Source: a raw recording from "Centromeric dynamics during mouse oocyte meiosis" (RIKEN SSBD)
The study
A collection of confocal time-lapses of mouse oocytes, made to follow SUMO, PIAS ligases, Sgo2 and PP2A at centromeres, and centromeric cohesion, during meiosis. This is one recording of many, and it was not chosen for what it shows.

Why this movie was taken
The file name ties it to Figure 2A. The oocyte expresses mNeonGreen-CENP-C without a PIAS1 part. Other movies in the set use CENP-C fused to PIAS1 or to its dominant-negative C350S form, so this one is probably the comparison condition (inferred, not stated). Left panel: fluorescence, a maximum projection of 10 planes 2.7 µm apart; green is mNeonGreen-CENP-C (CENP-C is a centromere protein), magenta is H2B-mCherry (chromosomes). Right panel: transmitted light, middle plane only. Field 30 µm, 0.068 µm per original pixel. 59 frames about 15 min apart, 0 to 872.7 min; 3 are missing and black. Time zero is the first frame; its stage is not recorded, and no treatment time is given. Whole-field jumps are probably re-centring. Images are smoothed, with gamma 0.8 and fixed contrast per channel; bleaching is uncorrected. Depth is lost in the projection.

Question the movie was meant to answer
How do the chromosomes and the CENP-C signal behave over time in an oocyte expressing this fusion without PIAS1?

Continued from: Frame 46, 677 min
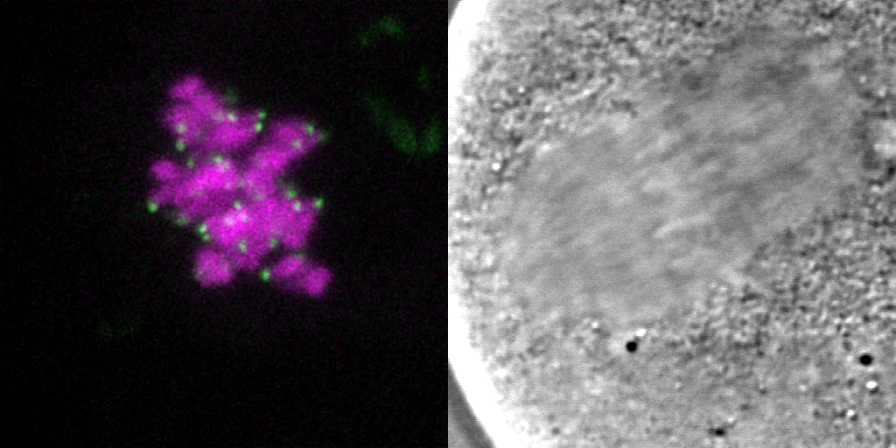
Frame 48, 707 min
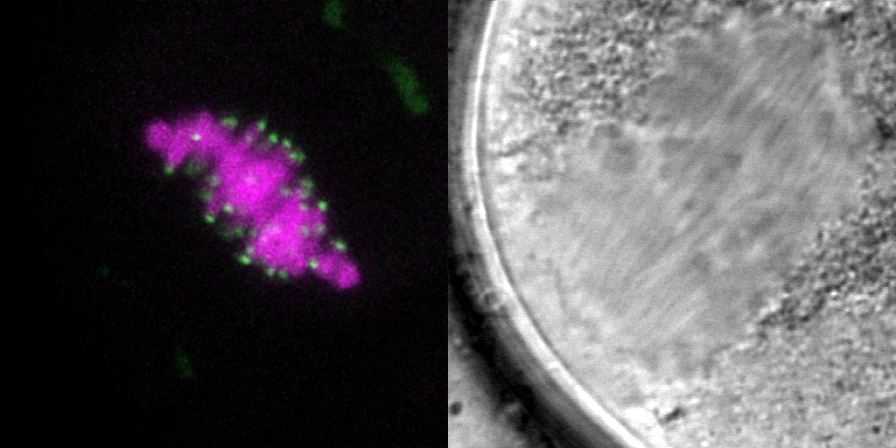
The oocyte has assembled a clear metaphase I plate, about 10.5 hours after envelope breakdown. At 692 min the bivalents close ranks. By 707 min they form a straight band about 17 µm long, with roughly a dozen CENP-C foci along each pole-facing edge. The middles of these rows lie about 5 µm apart across continuous chromatin, as expected when homologous kinetochores are pulled to opposite poles while arm cohesion beyond the chiasmata holds. Anaphase has therefore not begun. Congression probably contributes, but continued tilting to side view also narrows the band.

The extrachromosomal CENP-C ring at one pole becomes a bar parallel to the plate, as a ring seen edge-on should. Fainter spots mark the opposite pole, supporting a broad, barrel-like spindle with fusion at its pole structures.

The leading pole now lies within a few micrometres of the cortex. The plate itself is about 15 µm from the cortex along the spindle axis, only some 2–3 µm nearer than at 677 min, so migration over this interval is slight. Actin-driven migration could explain it, but rolling or tilt could too.

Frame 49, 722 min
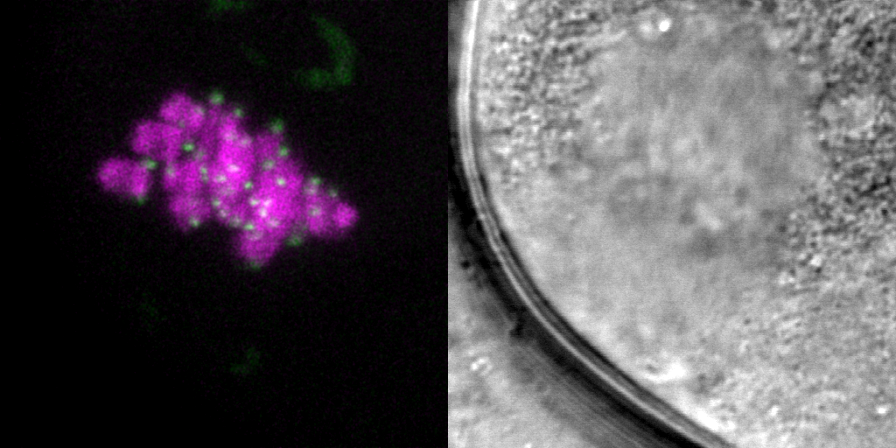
The oocyte tilts its metaphase I spindle partly back out of side view, so the plate now appears obliquely rather than breaking up or dividing. The bar of CENP-C at the pole away from the cortex opens into a crescent, as a ring seen edge-on would when tipped, while the projected pole-to-pole distance falls slightly, from about 24 to 21 µm. The spindle axis also swings by roughly 20°.

The straight band accordingly widens, the left rim bivalents become separate bodies again, and many CENP-C foci lie across the chromatin instead of in two edge rows. Anaphase I would be expected to carry the rows apart and open a gap, and neither is visible, so separase has probably not yet acted broadly. Very early separation could be hidden at this angle.

The striations fade, probably because microtubule bundles leave the transmitted-light plane. The leading pole stays about 4 µm from the cortex, so any further migration is small.

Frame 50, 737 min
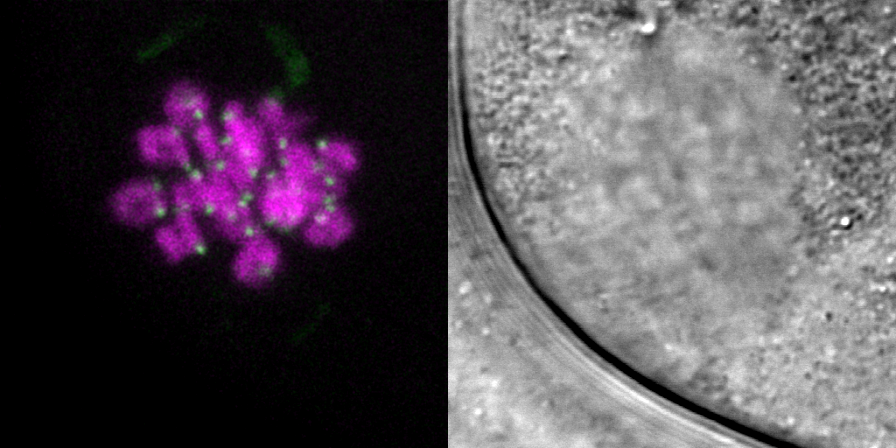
The oocyte still holds intact bivalents in meiosis I, about 11 hours after envelope breakdown, and tilts its spindle further from side view. The oblique plate opens into a rosette about 16 by 14 µm. Many rim bodies carry CENP-C foci inward, and the left one reappears as a closed ring. That loop implies persistent chiasmata and arm cohesion, so separase has probably not yet acted broadly.

The CENP-C crescent at the upper pole becomes two arcs, probably parts of one tipped pole ring. Projected pole separation falls only slightly, to roughly 19–20 µm, so the view remains oblique, not end-on. Tilt could account for most of the plate's broadening, but some bivalents may also have lost alignment.

The spindle axis swings on in the same direction, by roughly another 15–25°, so this is continued turning of the spindle or of the whole oocyte. The lower pole now lies about 6 µm from the visible cortex, but the altered edge suggests a different optical level, so retreat is not established.

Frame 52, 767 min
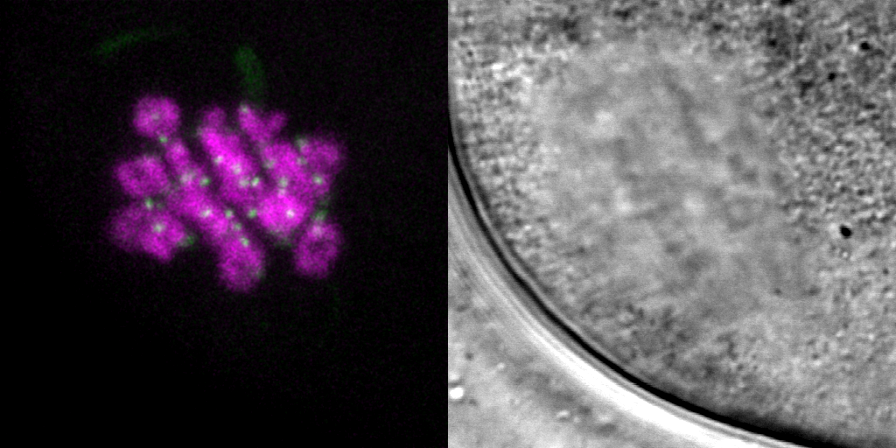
The oocyte still holds its bivalents in meiosis I, about 11.5 hours after envelope breakdown, but packs them into rows along a spindle still seen obliquely. By 767 min two chromatin-free lanes, partly lined with CENP-C foci, separate these rows. They run almost parallel to the line between the marked poles, as do faint streaks in the clear zone, which strengthens the earlier guess that microtubule bundles occupy such lanes. Anaphase I would instead open a gap across this axis, and none is visible. The lower-right bivalent turns into a closed ring by 752 min and keeps that form, implying intact chiasmata and arm cohesion.

Further tilt and a swing of roughly 15° probably create much of the rearrangement by superimposing bivalents from the near and far sides of the plate, although some may really be drawn together. The upper pole arcs persist, while the lower CENP-C patch nearly vanishes, more likely through depth or bleaching than pole loss.

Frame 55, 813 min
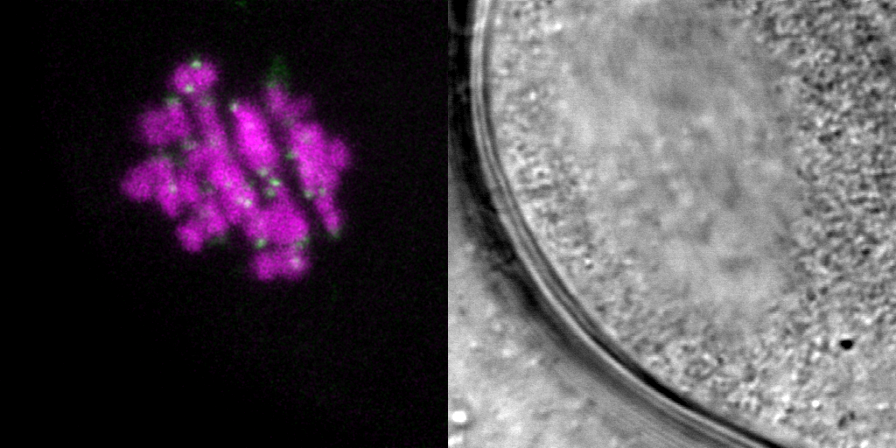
The oocyte still holds its bivalents in rows on an oblique meiosis I spindle more than 12 hours after envelope breakdown. Three sibling recordings with the same fusion separate their homologues far earlier, two of them roughly 5–8 hours after breakdown, so this oocyte is late and the fusion alone need not block anaphase. Unsatisfied spindle checkpoint, a higher dose of fusion or imaging stress could explain the delay; the movie does not distinguish them.

The rows keep their direction until 797 min, then swing about 15–20° by 813 min along with the clear zone, so chromosomes and spindle turn together, unless the oocyte rolls. A central rod carries CENP-C foci near both ends, about 5 µm apart and parallel to the lanes, from 782 min. It is a good candidate for a bioriented bivalent, though overlap is possible.

A small break opens below this rod by 813 min, but CENP-C foci cluster inside it. Anaphase would carry centromeres outward with arms trailing, so this is probably space between neighbouring bivalents. Closed rings remain visible at 797 min; their later loss fits rotation and does not show separase activity.

The farther pole arc largely leaves the field, so its disappearance is not disassembly.

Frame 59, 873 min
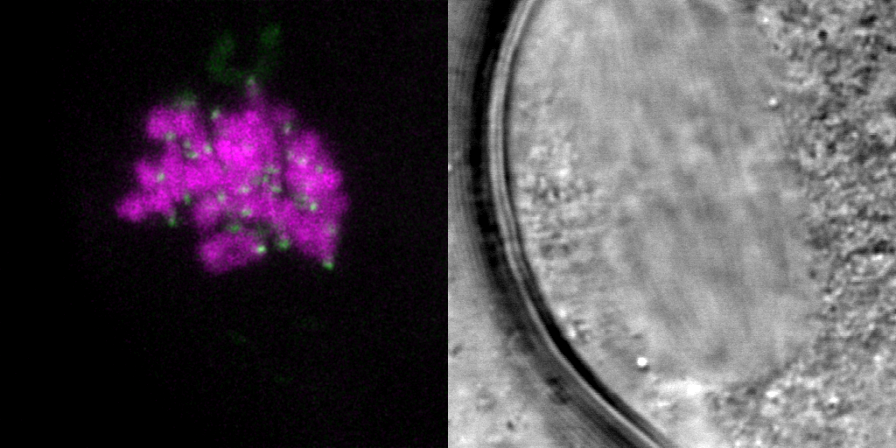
The oocyte ends the recording still in meiosis I, about 13.5 hours after envelope breakdown, with no homologue separation or polar body visible. The lowest bivalent turns into an open, closed-contour ring about 4–5 µm across by 843 min and remains an oval with a dim centre at 873 min, strong evidence that its chiasmata and arm cohesion persist. Separase has therefore probably not acted broadly.

The clear zone and its streaks come to lie more nearly alongside the cortex. The chromosome lanes hardly turn between 813 and 843 min, then largely close by 873 min. Tilt and overlapping bivalents probably explain this, since CENP-C foci scatter across the chromatin instead of forming two separating rows. The break below the central rod also fills, supporting space between bivalents.

The farther pole's CENP-C arcs return as a U-shaped crescent, with very faint patches opposite, so pole association persists. Centromeric foci also persist. Incomplete biorientation, checkpoint activity, fusion effects or imaging stress could each prolong meiosis I; this movie cannot distinguish delay from arrest.

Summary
The mouse oocyte dismantles its nucleus, then builds a spindle that must pull homologous centromeres toward opposite poles while chiasmata and arm cohesion hold each bivalent together. This oocyte started in prophase I with about a dozen CENP-C foci, probably clustered centromeres, and a fainter CENP-C patch at the nuclear edge. The envelope broke down at 60–75 min; chromatin collapsed into clumps, and CENP-C coated the arms. From 105 min the foci resolved and bivalents individualised, with centromeres mostly facing a central space, probably occupied by unlabelled microtubules. The extrachromosomal CENP-C broke into fragments around the nucleus, then gathered into a bar (271–286 min), probably a forming pole. The bivalents drew into a ragged band nearly parallel to it (346–376 min). The array then became a rosette, probably seen nearly end-on, that turned as a unit (481–617 min). At 662–707 min the spindle came into side view, and a metaphase I plate appeared with CENP-C along both pole-facing edges, so most bivalents were probably bioriented. One pole approached the cortex, probably by migration. The spindle then tilted and turned, scattering the foci in projection. At 873 min a ring-shaped bivalent persisted, with no anaphase I or polar body.

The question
The movie answers partly. Without PIAS1, CENP-C fusion stayed at discrete centromeric foci from prophase onward. Its arm coat was highest at 75–105 min, halved by 166 min and faded over the following hours, and a further pool lay outside the chromosomes. The chromosomes condensed, individualised (105–256 min) and formed a metaphase I plate, clearest at 707 min, where two CENP-C rows lay about 5 µm apart. From about 420 min roughly 35–40 foci could be distinguished, close to the 40 homologous centromeres. Individual foci faded and returned with rotation or depth, so gradual CENP-C loss cannot be measured with uncorrected bleaching. Homologue separation, sister-centromere protection and meiosis II cannot be assessed here, because anaphase did not occur by 873 min. Three sibling oocytes with the same fusion did separate homologues, by about 380–520 min of recording, so this one is not typical of the condition. One oocyte also cannot show PIAS1's effect.

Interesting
1. The CENP-C fusion follows the course expected of MTOCs: a patch beside the nucleus, fragments along its surface at breakdown, then bars, arcs and a broken ring at probable spindle poles. In other mouse oocytes MTOCs stretch, fragment and regroup into poles in this order (PMC4501430). Pole position is fairly secure; the link to MTOCs is probable, and excess fusion collecting there remains possible. A sibling shows only faint comparable spots, so expression level may matter. Test with pericentrin and tubulin labelling, endogenous CENP-C staining, an mNeonGreen-only control and graded expression.

2. The oocyte remains in meiosis I about 13.5 hours after envelope breakdown, whereas siblings with the same fusion divided hours earlier. Incomplete biorientation, checkpoint activity, fusion dose or phototoxicity could prolong it. Lack of anaphase is well supported; the cause, and delay versus arrest, are unknown. Test with longer imaging, uninjected and low-light controls, securin and Mad2 reporters, and Mps1 inhibition.

3. The spindle turns and tilts repeatedly: the rosette rotates by about 60° between 481 and 617 min, and after 707 min the spindle tilts and swings near the cortex, carrying its chromosomes. Weak cortical anchoring could allow the later movement. Coupled turning is likely, but oocyte rolling remains possible. Test with tubulin and cortical landmarks, full-depth imaging and actin perturbation.

